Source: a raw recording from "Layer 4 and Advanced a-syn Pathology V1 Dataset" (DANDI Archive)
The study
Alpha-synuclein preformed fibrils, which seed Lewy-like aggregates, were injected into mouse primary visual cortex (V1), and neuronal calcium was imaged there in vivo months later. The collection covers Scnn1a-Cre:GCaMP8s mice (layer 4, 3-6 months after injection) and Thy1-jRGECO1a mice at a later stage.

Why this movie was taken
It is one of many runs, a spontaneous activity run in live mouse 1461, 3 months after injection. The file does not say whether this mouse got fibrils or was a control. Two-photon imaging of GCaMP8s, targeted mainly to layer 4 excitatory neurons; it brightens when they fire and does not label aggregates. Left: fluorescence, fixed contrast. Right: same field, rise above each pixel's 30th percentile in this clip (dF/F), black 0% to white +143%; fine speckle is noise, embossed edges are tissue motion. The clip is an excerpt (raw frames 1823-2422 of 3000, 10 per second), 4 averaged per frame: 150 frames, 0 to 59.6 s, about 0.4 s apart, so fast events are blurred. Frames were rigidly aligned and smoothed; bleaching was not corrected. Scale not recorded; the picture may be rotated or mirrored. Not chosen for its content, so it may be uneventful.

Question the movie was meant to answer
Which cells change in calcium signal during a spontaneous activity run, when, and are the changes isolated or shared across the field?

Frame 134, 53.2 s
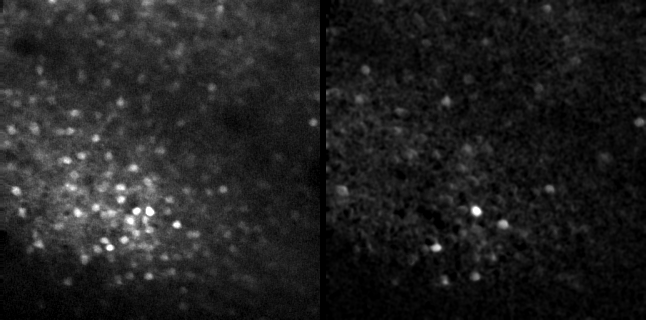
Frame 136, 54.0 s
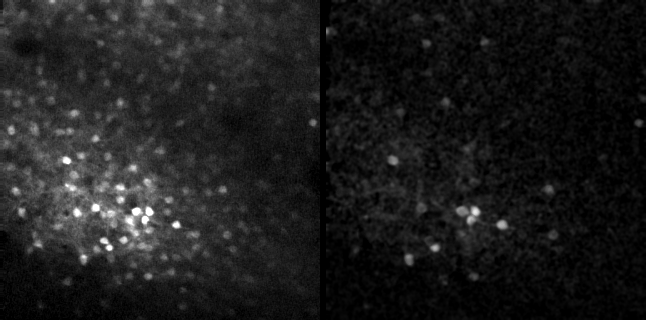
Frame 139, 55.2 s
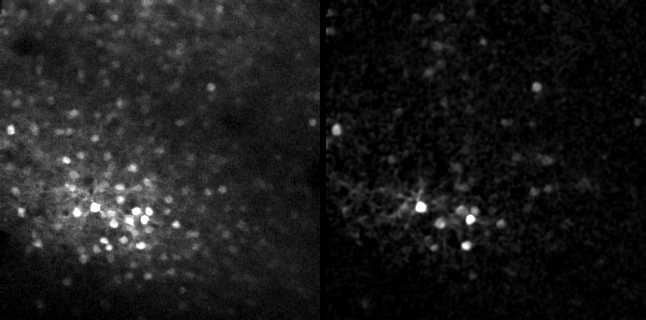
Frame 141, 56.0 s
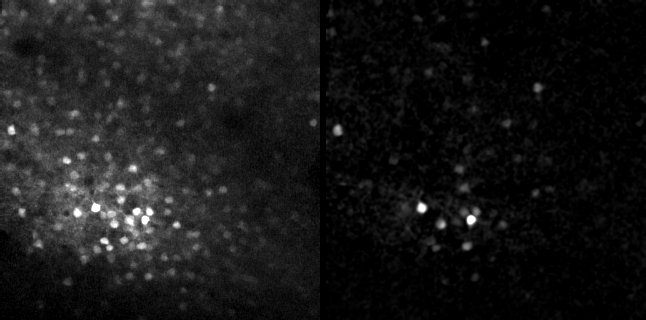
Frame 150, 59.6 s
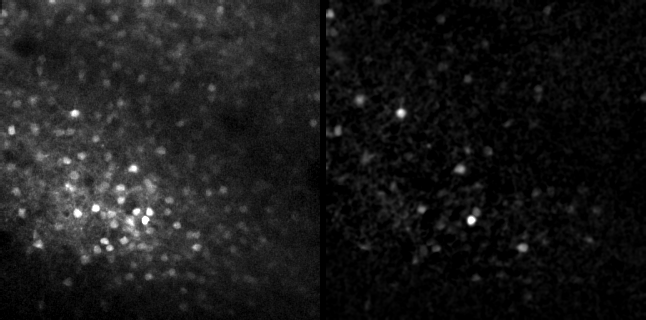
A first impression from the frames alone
The same layer 4 cells return in a similar order after two movement-linked neuropil events about 29 s apart. Seen: after the neuropil peak at 24.0 s, the sparse-facing neuron reaches the display ceiling at 25.2 s. A cell at the site of the branching processes and the far-flank cell appear by about 25.6-26.0 s, and the upper-edge cell then ramps slowly. After the broad rise at 53.2 s, the sparse-facing neuron reaches the ceiling at 54.4 s. A cell at the same branching site bursts at 54.8-55.2 s, the flank cell is clear by 55.2 s, and the upper-edge cell climbs through 56.0-59.6 s. The delay to the sparse-facing cell is about 1.2 s both times. The match is imperfect: the cell beside the mid-group neuron rises at 23.6 s, during the first haze, but only about 55.2 s the second time, and amplitudes differ greatly (the flank cell saturates once, then stays modest). Inference: arousal-linked or thalamic input may start a preferred recurrent sequence in layer 4. The main rival is the tissue passing through the same depths in the same order after similar movements.

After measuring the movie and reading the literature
Some cells return after movement; order unproven
In one minute of resting activity in one mouse's visual cortex, 14 of the 30 nerve cells that brightened after one tissue movement brightened again after another about 29 seconds later, but not freshly after a third in between, and neither a fixed order nor a repeat of the sudden onsets could be shown.

The claim needs three things: the same cells starting to fire, in a like order, after like movements. Fast onsets shared between the two events do not exceed chance in any of six definitions (p=0.07-0.37), other movements do not reproduce the pattern, and order is inconclusive. Depth could not be measured. These limits come first.

What is seen is narrower. Averaged over the seconds after movements at about 24 and 53 s, 30 and 24 of 133 active cell bodies brightened, and 14 were shared where about 5 are expected; the response patterns correlate at 0.45, above 99% of arbitrary time pairs. It holds in dense and sparse regions. Yet 16 of the 30 did not return, the strongest responders share only 2 of 11 and 8, and only 1 of 15 field-peak pairs in this movie passes the 95th percentile. The pair was chosen by eye from one minute.

Border padding confirms tissue movement at both events and also at the start and at 32 s. The movement at 32 s brought up different cells; its standing brightness resembles the first event because earlier cells were still bright. The start-of-clip movement matched neither.

The equal 1.2 s delay is a display-ceiling reading: the sparse-facing cell first rose before the first neuropil peak but after the second. Its neighbour lagged by 0.3 and then 1.0 s, and the flank and upper-edge cells swap order in one panel but not the other. Order correlations of 0.40-0.68 are matched by 3-14% of other time pairs. Averaging to 0.4 s and saturation make order hard to read.

What might bring the cells back? Two cells, sparse-facing and mid-group neighbour, pass every fast-step test, and the neighbour jumps and decays as calcium would. But fine texture far from responsive cells also returns (r=0.36), and so does brightness in cells without fast steps (0.34). This fits dendritic activity or a repeated focal depth. I put partial co-activity at about 45%, depth as main cause 25%, chance 20%. These are judgements. Arousal, thalamic drive and recurrence are untested, and the mouse's injection is unknown.

In three other movies, overlap was near chance, by a weak test. The record does not report this and no source paper was found. The nearest result is PMC2597736, where layer 4 slices repeat membership and order over many trials; awake layer 2/3 ensembles and sequences also recur, PMC8376248, and axial motion is a published confound, PMC7318612. Nothing new is established by two events.

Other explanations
1. Repeated focal depth accounts for most of the overlap (about 25%; a partial contribution is more likely). FOR: with responsive cells masked to 16 px, fine texture change still correlates between events at r=0.36 in the dense region (99.9th percentile) and 0.06-0.08 in the top and right regions (96-99th), lasting about 24-33 s and 54-57 s; recurrence also in ROIs without fast steps. AGAINST: texture may be dendrites/neuropil; lateral position had returned by 25.6 s while texture stayed; the 32 s movement gives r=-0.26, though texture was already raised then; fast single-cell steps. Not excluded.
2. Chance overlap of slow transients, selected from one minute (about 20%). FOR: fast onsets at chance; two events chosen by eye; 1 of 15 field-peak pairs; transients of 5-15 s. AGAINST: circular-shift p=0.0003, 99.3rd percentile of time pairs.
3. Stereotyped recurrent or thalamically triggered sequence (about 5%). FOR: positive order correlation; precedent in slices. AGAINST: 0.3 against 1.0 s neighbour lag, left-panel flank/upper-edge swap, order null 3-14%, no repeat at 0 s or 32 s.
4. Neuropil leakage (about 5%): disfavoured, as r is higher at 1.6-4 s, after the haze (0.52), and the 32 s haze does not reproduce it.

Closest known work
NEAREST, PMC2597736 (opened, passages): layer 4 of mouse somatosensory thalamocortical slices; spontaneous and thalamically triggered coactivations share 60-64% of cells, and 60-68% of active neurons keep the same sequence, above reshuffles. Same: layer 4, recurrent membership and order. Different: juvenile slice, UP states of 0.5-3 s, 69-165 movie pairs, no movement. Left as new: only awake V1 and a several-second scale, neither established here from two events.
PMC8376248 (opened, passages): spontaneous ensembles and seqNMF sequences recur over weeks in layer 2/3 visual cortex of awake mice, with locomotion correlations. Different: layer 2/3, about 1 s windows, many repeats.
PMC7318612 (opened, passages): axial shifts of several microns alter V1 two-photon signals and their apparent link to running. Same: the rival. Different: synaptic boutons; larger structures are said to change relatively little.
PMC8643497 (opened, passages): striatal fibril seeding raises spontaneous activity, whisking response and synchrony in layer 2/3 somatosensory cortex. Different: layer, area, no order; injection status here unknown.

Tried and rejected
Fast-onset overlap as support: rejected, 0 of 6 definitions significant. Start-of-clip movement as a third repeat: rejected. Standing level at 32 s as a repeat (r=0.56, 0.45): rejected, persistence of earlier brightness. Order p=0.0008 at one threshold: not kept, since time-pair null gives 3-14%. Neuropil leakage and a few bright cells as the whole effect. Depth recurrence, tested by masking cells and regressing lateral shift and blur: neither rejected nor proven; projection traces step inside their training windows, so only values outside are used.

PROCESSING: averaging four raw frames blurs onsets to 0.4 s, so short order is unreadable; the 60 s excerpt leaves two to four movements; rigid alignment leaves depth and warping uncorrected; display saturation hides amplitude and made the equal delay; the 30th-percentile baseline is shared across the clip but the left-panel analysis does not use it. A single optical plane cannot separate depth from firing. These could produce the delay and part of the recurrence, but not the isolated fast steps alone.

